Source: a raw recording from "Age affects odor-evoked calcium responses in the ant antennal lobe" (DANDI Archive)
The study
The authors image calcium in the antennal lobe of living clonal raider ants (Ooceraea biroi) during odour stimulation, and ask whether odour coding differs between young, nurse-like ants (about two weeks old) and older, forager-like ants (about two months old). The odours are five general odorants and two alarm pheromones, at 3% or 48% in paraffin oil; the solvent is also given.

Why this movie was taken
It is one of many recordings in that collection and was not chosen for what it shows. An 18-day-old clonal line B worker (ie1-DsRed, ObirOrco-QF2, 15xQUAS-GCaMP6s) is given 48% 4-methyl-3-heptanone, an alarm pheromone, triggered from 2.4 to 7.4 s. GCaMP6s reports calcium in Orco-positive olfactory sensory axons in the glomeruli. Two-photon, right antennal lobe; up is lateral, right anterior, though the picture may be rotated or mirrored. Top row: mean of 4 planes 25-70 µm deep; bottom: 4 planes 85-130 µm deep. Left: fluorescence. Right: dF/F against the first 3 volumes (dark grey none, brighter a rise, darker a fall). 40 volumes, 1.21 s apart, 0-47.18 s; 0.385 µm per pixel. Only 8 of 33 planes are used. Aligned in x and y only: depth shifts can cause flicker or mottling, and bleaching slow dimming.

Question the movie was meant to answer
Does calcium in the glomeruli change around the odour presentation and, if so, where, when and in which direction?

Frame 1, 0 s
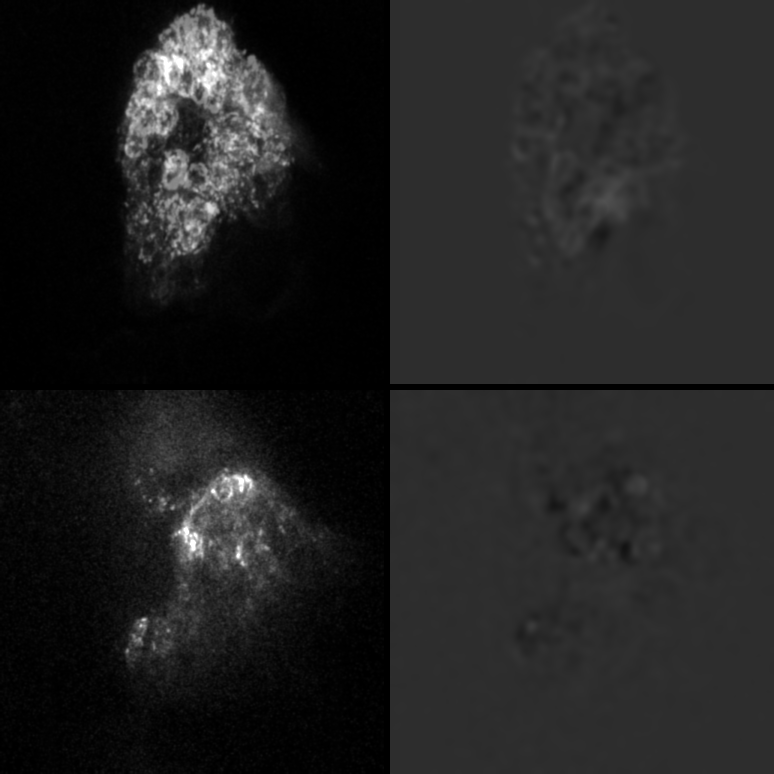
This is the antennal lobe, the ant's first olfactory relay, seen through the axon terminals of its Orco-positive sensory neurons. Each neuron typically expresses one odorant receptor, which forms a cation channel with Orco, and neurons sharing a receptor converge on the same glomerulus. Odour binding depolarises the neuron in the antenna, spikes travel to the lobe, and calcium enters the terminals to drive transmitter release onto projection and local neurons; GCaMP6s reports that calcium. Clonal raider ants have about 500 glomeruli, and earlier work found that alarm pheromones activate only a few of them. The test is whether 4-methyl-3-heptanone, at a high dose, does so in this young worker.

The lobe is now at rest, before the odour. The superficial terminals form tightly packed glomeruli, many outlined as rings, around a core with little signal, probably neuropil or tracts lacking labelled axons. Deeper, labelled axons form an arched band of glomeruli and a small separate cluster. This brightness mixes sensor expression, axon density and resting calcium, so it does not rank activity. Because this volume belongs to its own baseline, the faint rise beside a small fall in the medial superficial lobe is more likely slight depth movement or spontaneous fluctuation than an odour response.

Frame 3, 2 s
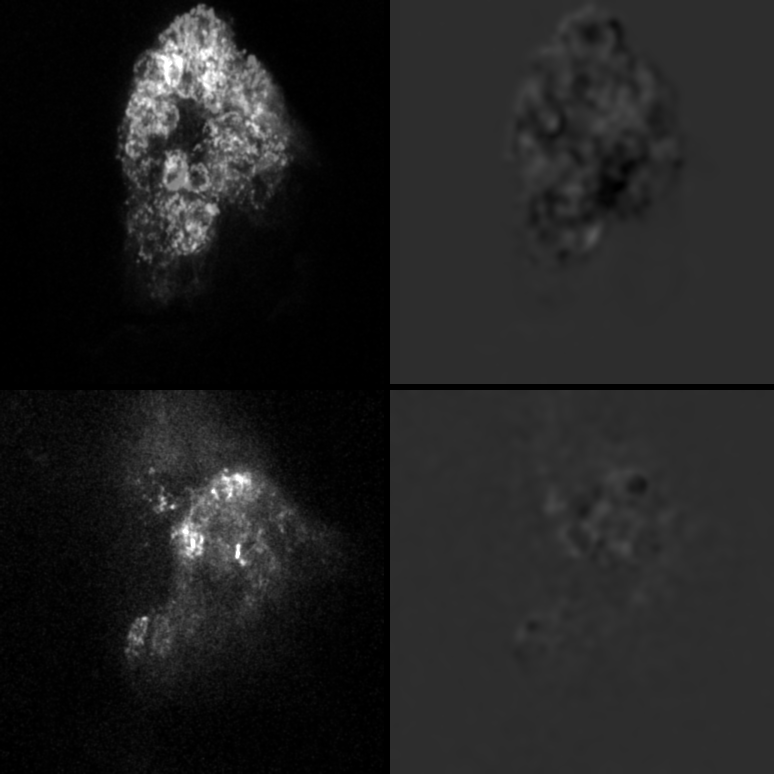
The lobe shows no recognisable odour response yet. This volume begins about when the odour is triggered, and vapour must still reach the antenna, open receptor–Orco channels and send spikes to the terminals.

The lobe probably moved in depth instead. In the deeper arch, one glomerulus outlined as a ring a moment ago has lost that outline and become patchy, and the superficial glomeruli also show altered internal texture. Calcium entry should brighten a glomerulus without rearranging its axons. In a living ant, muscle contraction, gut movement or haemolymph pumping could shift the brain this way.

The medial superficial terminals have gone from a slight rise to the strongest fall, with a small rise beside it. That is not evidence of inhibition: the three baseline volumes must average to about zero, so an early excess forces a later deficit. The reversal supports the earlier reading of movement, though spontaneous fluctuation remains possible. A true response must exceed this flicker and stay within whole glomeruli.

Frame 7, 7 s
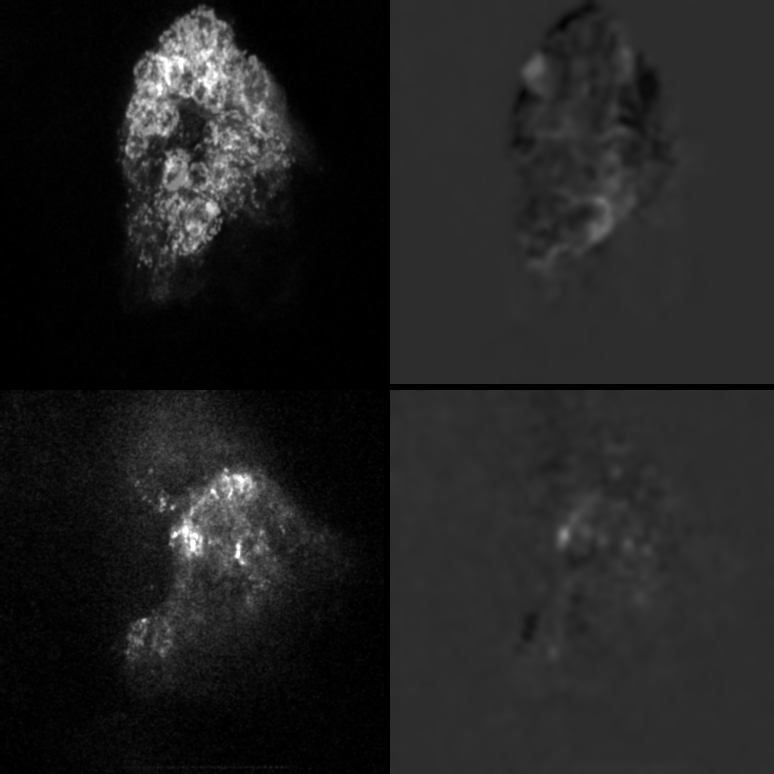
One glomerulus may now be responding to the alarm pheromone. At the posterolateral edge of the superficial lobe (if the stated orientation holds), a compact, glomerulus-sized patch brightened at about 6 s and stayed bright through this volume. Calcium entering the terminals of axons that share one receptor would produce such a confined rise. It began more than 3 s after the trigger, so vapour delivery would probably account for most of the delay, since spikes reach the lobe in milliseconds.

The brain is also still moving, which keeps this provisional. The lobe's outer margins have darkened while an arc along its medial edge has brightened, replacing the earlier fall there; paired edges like these fit tissue shifting or tilting better than excitation and inhibition. In the deep lobe, a ring-like rise at 4–5 s shrank to a small spot, and the separate cluster lost signal as its texture changed, so neither is a convincing response. Most glomeruli show no whole-glomerulus rise.

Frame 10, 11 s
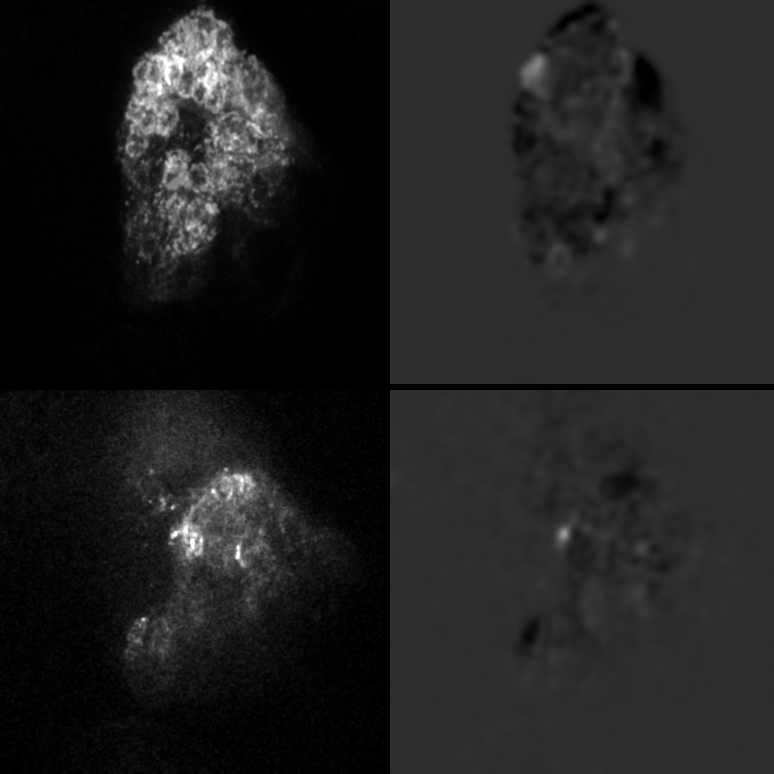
The candidate alarm-responsive glomerulus keeps gaining calcium after the odour trigger ends at 7.4 s. Its signal climbs from about 24% above baseline at 7 s to nearly 40% at 10–11 s, while the lobe as a whole dims by a few per cent. The rise fills an outlined glomerulus about 11 µm across, with the interior gaining more than the rim, whereas the medial arc fragments and partly reverses into a fall. This different time course strengthens the case for calcium entry into one glomerulus's terminals. Lingering vapour, prolonged receptor firing and slow calcium clearance could all sustain the signal; GCaMP6s decay, typically a second or two, adds some lag but would not explain a further rise by itself.

Movement is not excluded, because the lobe's darkened outer margins also persist and a different slice through a ring-shaped glomerulus could also fill its interior. In the deep lobe, the small spot at the posterior end of the arch has also persisted and sharpened, so I dismissed it too readily. Still, it covers only the edge of a bright glomerulus, where a small displacement could mimic activation. There is still no widespread glomerular activation.

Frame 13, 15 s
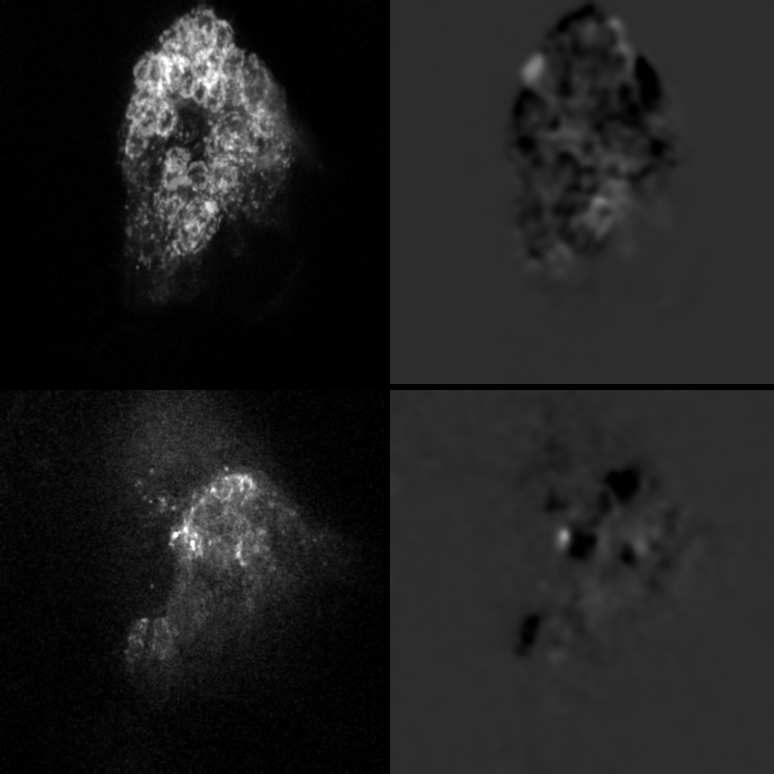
The candidate alarm-responsive glomerulus still shows raised signal more than 7 s after the trigger ended, while much of the lobe around it shifts again. The posterolateral patch has stayed in place, though it is slightly narrower. GCaMP6s decay alone would probably have dimmed it by now, so either its receptor neurons are still firing, perhaps in lingering vapour, or a lasting depth shift has moved brighter terminals into view. Persistence alone cannot separate these.

The medial superficial terminals deepen their fall at 12 s, then switch to a rise by 13 s that broadens by 15 s, amid mottled falls elsewhere. So fast a reversal, with changing texture, fits tissue movement better than inhibition followed by excitation.

In the deep lobe, the small bright spot now abuts a strong fall that appeared at 12 s in the same bright glomerulus. This pairing suggests displaced axons and weakens the spot as a response. No new whole-glomerulus activation has appeared.

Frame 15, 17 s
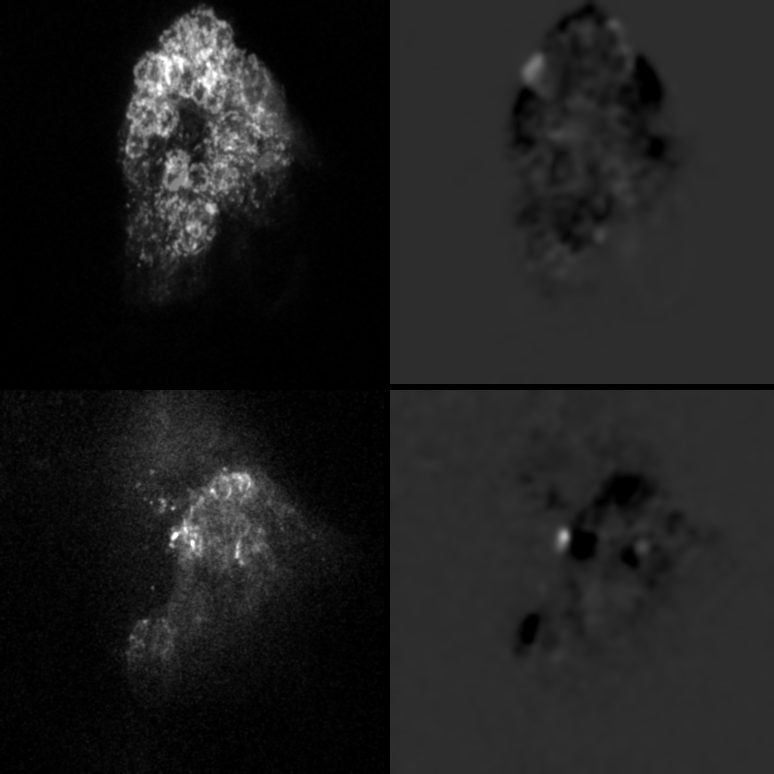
The medial superficial terminals lose their latest rise within about 2 s: it shrinks to a thin crescent at 16 s and has given way to a mottled fall by 17 s. GCaMP6s could fade this quickly, but calcium clearing from a glomerulus should dim it in place, not leave a crescent and push the signal below baseline. Renewed tissue movement remains the better explanation.

The candidate alarm-responsive glomerulus still holds most of its calcium signal nearly 10 s after the trigger ended, easing only from about 36% to 30% above baseline. Its rise still overlaps a ring-outlined glomerulus at the posterolateral edge. However, it directly borders a strong fall along the same margin, a pairing I gave too little weight earlier. Sustained receptor firing is still possible, but so is a lasting shift that brought this glomerulus further into the imaged planes.

In the deep lobe, the spot and its neighbouring fall both strengthen slightly, and the falls at the arch's lateral top and in the separate cluster deepen too. The labelled axons' fine pattern also matches the baseline less well, so these opposite changes probably reflect tissue still drifting to a new position. No new glomerulus has joined.

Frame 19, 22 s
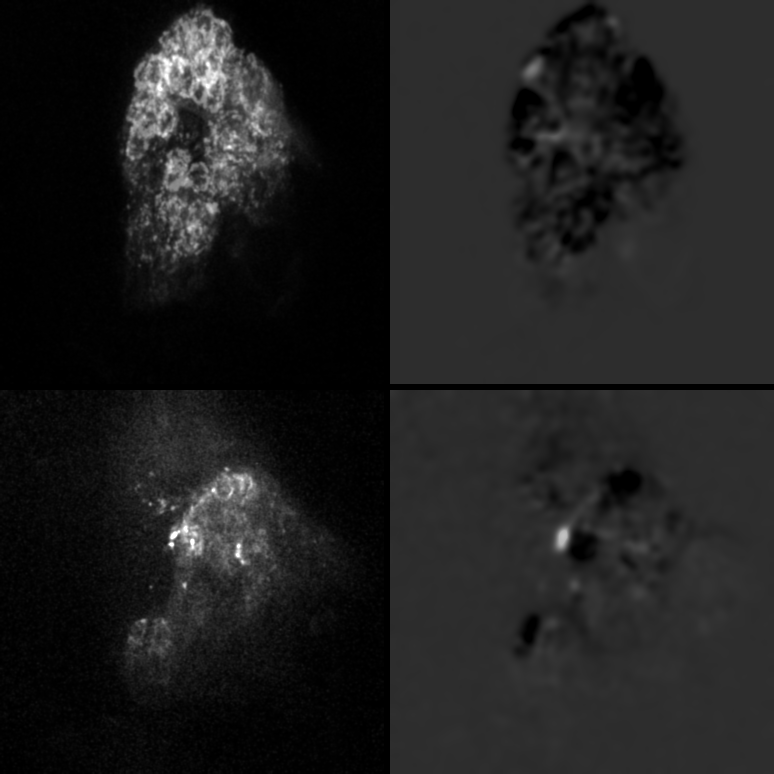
The superficial lobe probably shifts again, and the candidate alarm-responsive glomerulus weakens with it. Its posterolateral patch stays in place but drops from about 30% to 17% above baseline by 22 s, about 15 s after the trigger ended, rebounding briefly at 19 s. Calcium clearance as receptor firing wanes could contribute, but the whole superficial lobe also dims over the same seconds, to about 14% below baseline. Measured against the lobe, the glomerulus has lost little, so the decline cannot be read as a clean recovery.

The falls are mottled within glomeruli and strengthen noticeably within the last volume. Bleaching should be slower and smoother, although it may account for part of the gradual dimming, and presynaptic inhibition would more likely dim whole glomeruli. The medial terminals also show a thin crescent of rise at 19 s that shrinks to a spot at 21 s and is gone at 22 s, again fitting moving tissue edges.

In the deep lobe, the spot keeps strengthening, still paired with its adjoining fall, while a smaller fall in the arch's interior fades. A rise still growing 15 s after the trigger favours displaced axons over an odour response. No new glomerulus joins.

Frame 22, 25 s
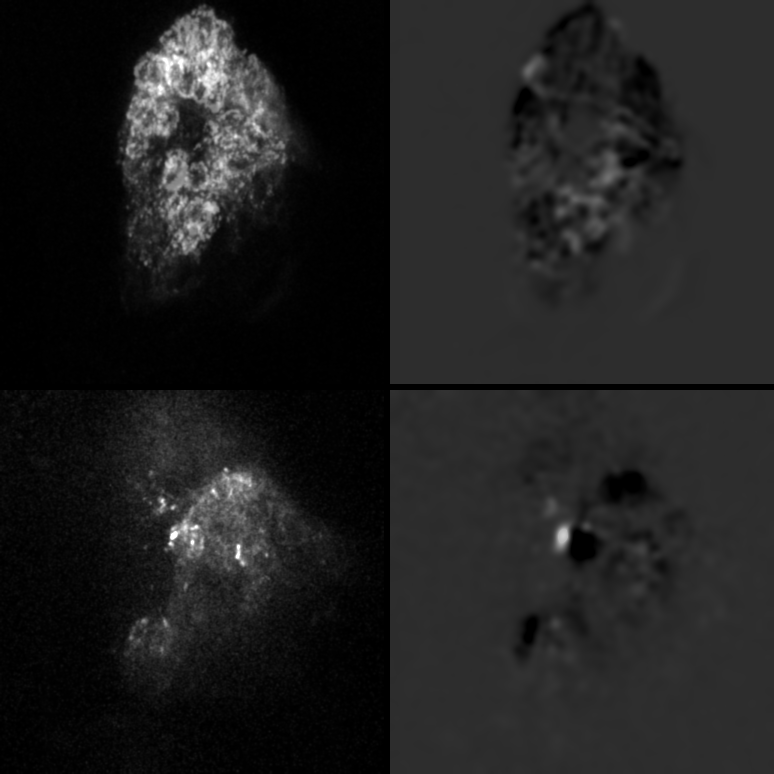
The superficial lobe probably moves back and then shifts into another position. The falls that deepened by 22 s partly lift at 23 s, which is too quick a reversal for bleaching and supports brief movement. By 25 s the medial terminals show a rise broken into patches, next to a strong fall toward the anterior margin. The low-signal core also looks wider and the glomerular texture changes. At the same moment the lateral top of the deep arch loses its ring outlines. Such changes at both depths fit whole-brain displacement better than a delayed odour response.

The candidate alarm-responsive glomerulus remains about 20% above baseline some 18 s after the trigger ended, roughly half its peak. It regained only a little when the surrounding falls lifted, so its dimming is probably partly calcium clearing as receptor firing wanes, though a depth shift could also contribute. The deep spot reaches its strongest rise at 24 s, more than doubling its baseline signal, and its neighbouring fall strengthens again by 25 s. So late a peak still suggests displaced axons.

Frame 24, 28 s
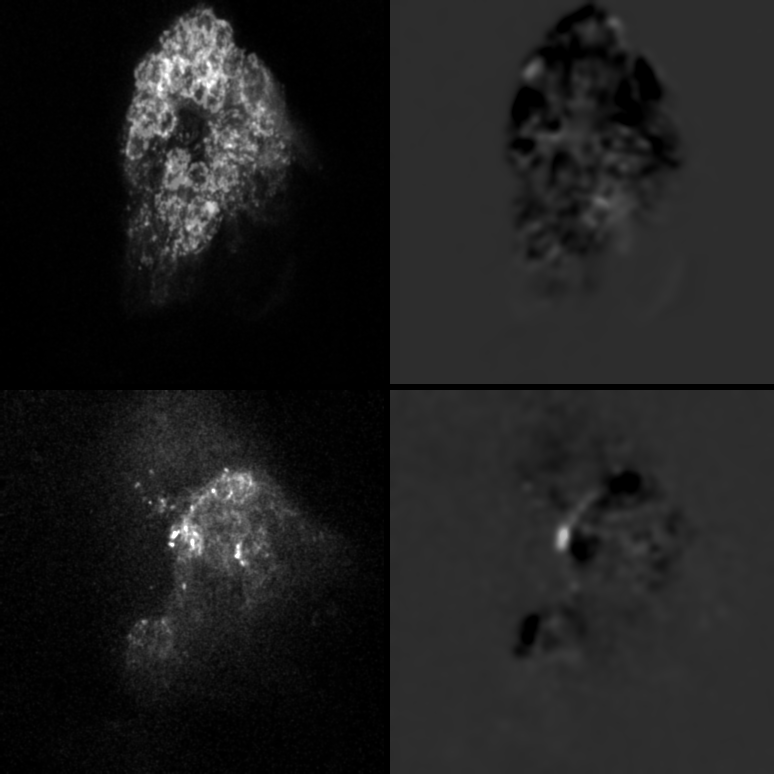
The superficial lobe probably keeps shifting in depth rather than starting a late odour response. The medial terminals' patchy rise at 25 s collapses at 27 s into a crescent along their anterior edge and is only a faint remnant by 28 s. Meanwhile, falls deepen across the lateral lobe and both of its margins, and the glomerular rings around the core change outline. Calcium clearing should dim the same terminals in place, not narrow them to an edge.

The candidate alarm-responsive glomerulus holds at about 18% above baseline at 27 s, then drops abruptly to about 6% at 28 s, about 20 s after the trigger ended. That step comes as the surrounding falls deepen and the lobe's texture departs furthest from baseline, so most of it is probably movement rather than sudden calcium clearance.

In the deep lobe, the persistent spot gains a thin rise along the arch's posterolateral border while its paired fall weakens. A rise along a border, not filling a glomerulus, suggests displaced axons.

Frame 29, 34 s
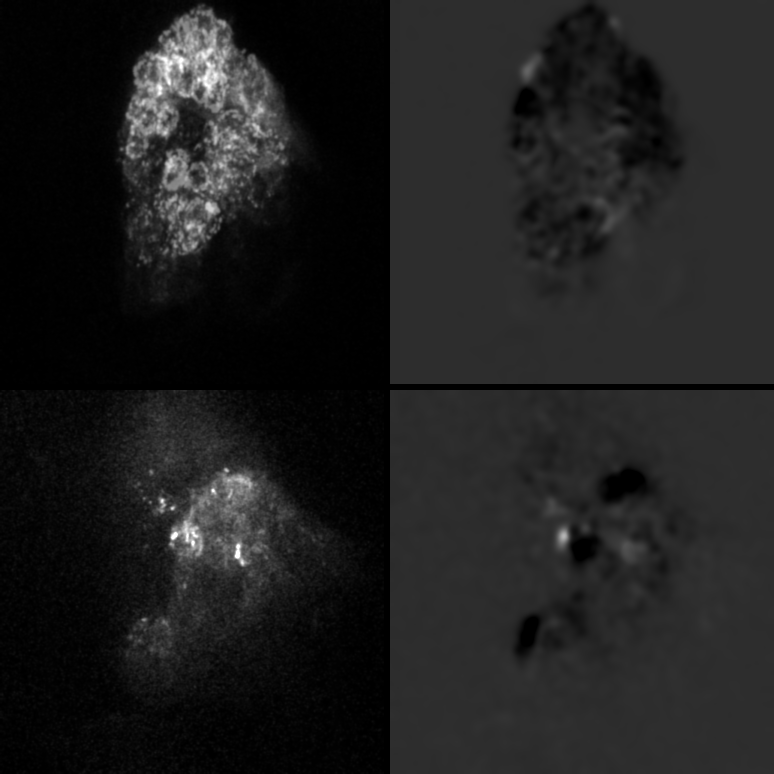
The superficial lobe probably moves partway back toward its baseline position. The falls at its lateral and anterior margins shrink from 29 s and are shallower and more mottled by 34 s, and the glomerular texture again resembles the baseline more closely. Bleaching would not reverse like this, yet the lobe as a whole stays about 11% below baseline, so bleaching or remaining drift probably underlies the rest. The medial terminals still flicker: a crescent of rise at 30 s spreads into patches at 31 s, becomes a fall by 33 s, then partly returns at 34 s.

The candidate alarm-responsive glomerulus recovers from its abrupt dip to about 15% above baseline at 31–33 s as the falls around it lift, then stands at about 11% at 34 s, about 27 s after the trigger ended. The rebound shows that tissue position affects its signal. Even so, it regains less than half its peak, so a slow decline in calcium as receptor firing wanes probably runs underneath. The strong fall beside it persists.

In the deep lobe, the thin border rise disappears by 31 s and the spot shrinks, consistent with displaced axons. A faint rise inside the arch at 34 s is no larger than earlier flicker, so no new glomerulus has convincingly responded.

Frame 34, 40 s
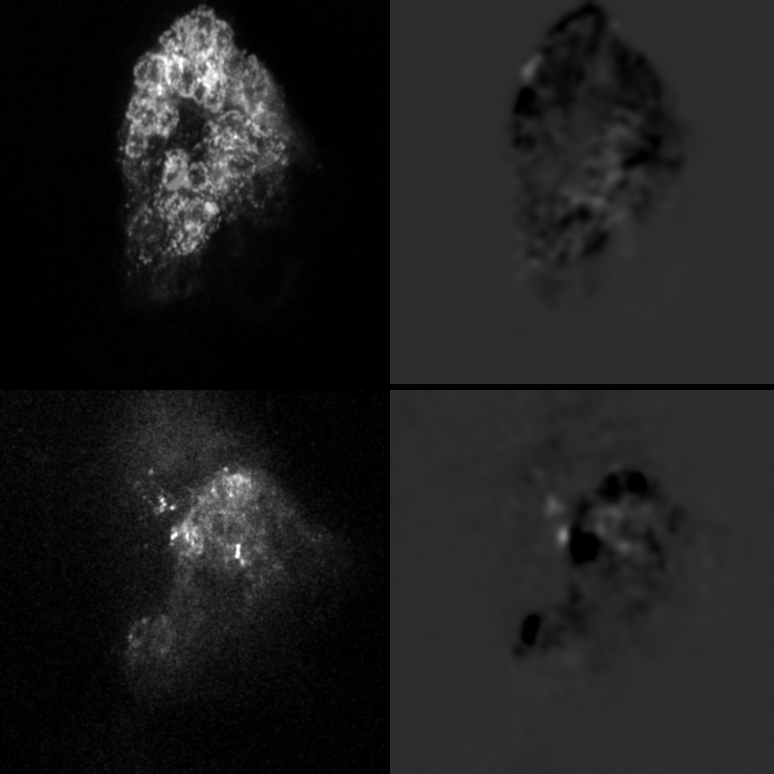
The deep lobe probably shifts in depth again, with no sign of a new odour response. The faint rise inside the arch, which I dismissed at 34 s as flicker, has persisted and by 40 s is broader and patchy. Over the last volume, however, falls extend along the arch's lateral and posterior border, and the labelled axons look more evenly spread within it. A rising interior inside a falling rim fits a different slice through the same axons better than calcium entry about 32 s after the trigger ended. The persistent spot dims as its paired fall enlarges, again suggesting displaced axons.

In the superficial lobe, the medial terminals' rise peaks at 36 s, narrows to a crescent by 39 s and largely fades by 40 s, as in earlier movements. The candidate alarm-responsive glomerulus keeps losing signal, from about 11% to 6% above baseline, while the lobe around it holds steady. With its surroundings stable, this slow decline fits calcium falling as receptor firing wanes. Only a narrow strip beside the neighbouring strong fall stays clearly raised, and that edge may be displaced tissue.

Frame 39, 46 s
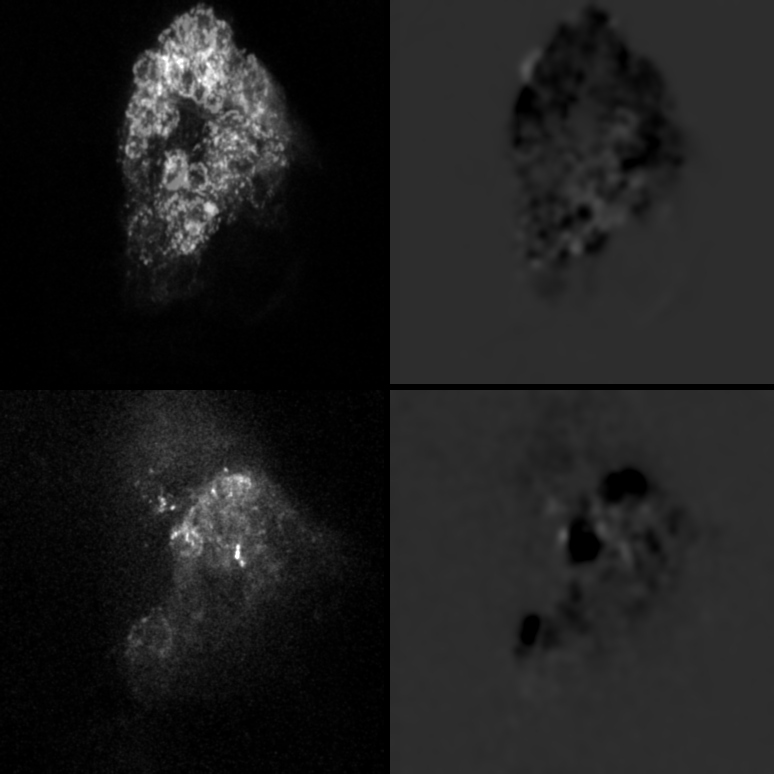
The superficial lobe probably shifts in and out of position again, with no new odour response. In the medial terminals, a fall spreads as a band at 42–44 s, a rise appears directly beside it at 45 s, and by 46 s both have broken into mottling. Paired bands that form and dissolve within a volume or two fit moving glomerular borders better than inhibition next to excitation.

In the deep lobe, the rise inside the arch fades to a thin streak and the persistent spot dims further, while the falls at the arch's lateral top merge. Those axons probably still lie at a different depth from the baseline, although lowered resting calcium cannot be excluded.

The candidate alarm-responsive glomerulus, taken as a whole, is back within a few per cent of its baseline nearly 39 s after the trigger ended. Only a small strip at its outer edge stays raised beside the strong fall. The lobe has meanwhile dimmed by about 11%, so a modest excess relative to its neighbours remains. An early onset followed by a slow decline fits odour-driven calcium entry better than a lasting displacement, although the edge strip may be displaced tissue. No convincing inhibition appears.

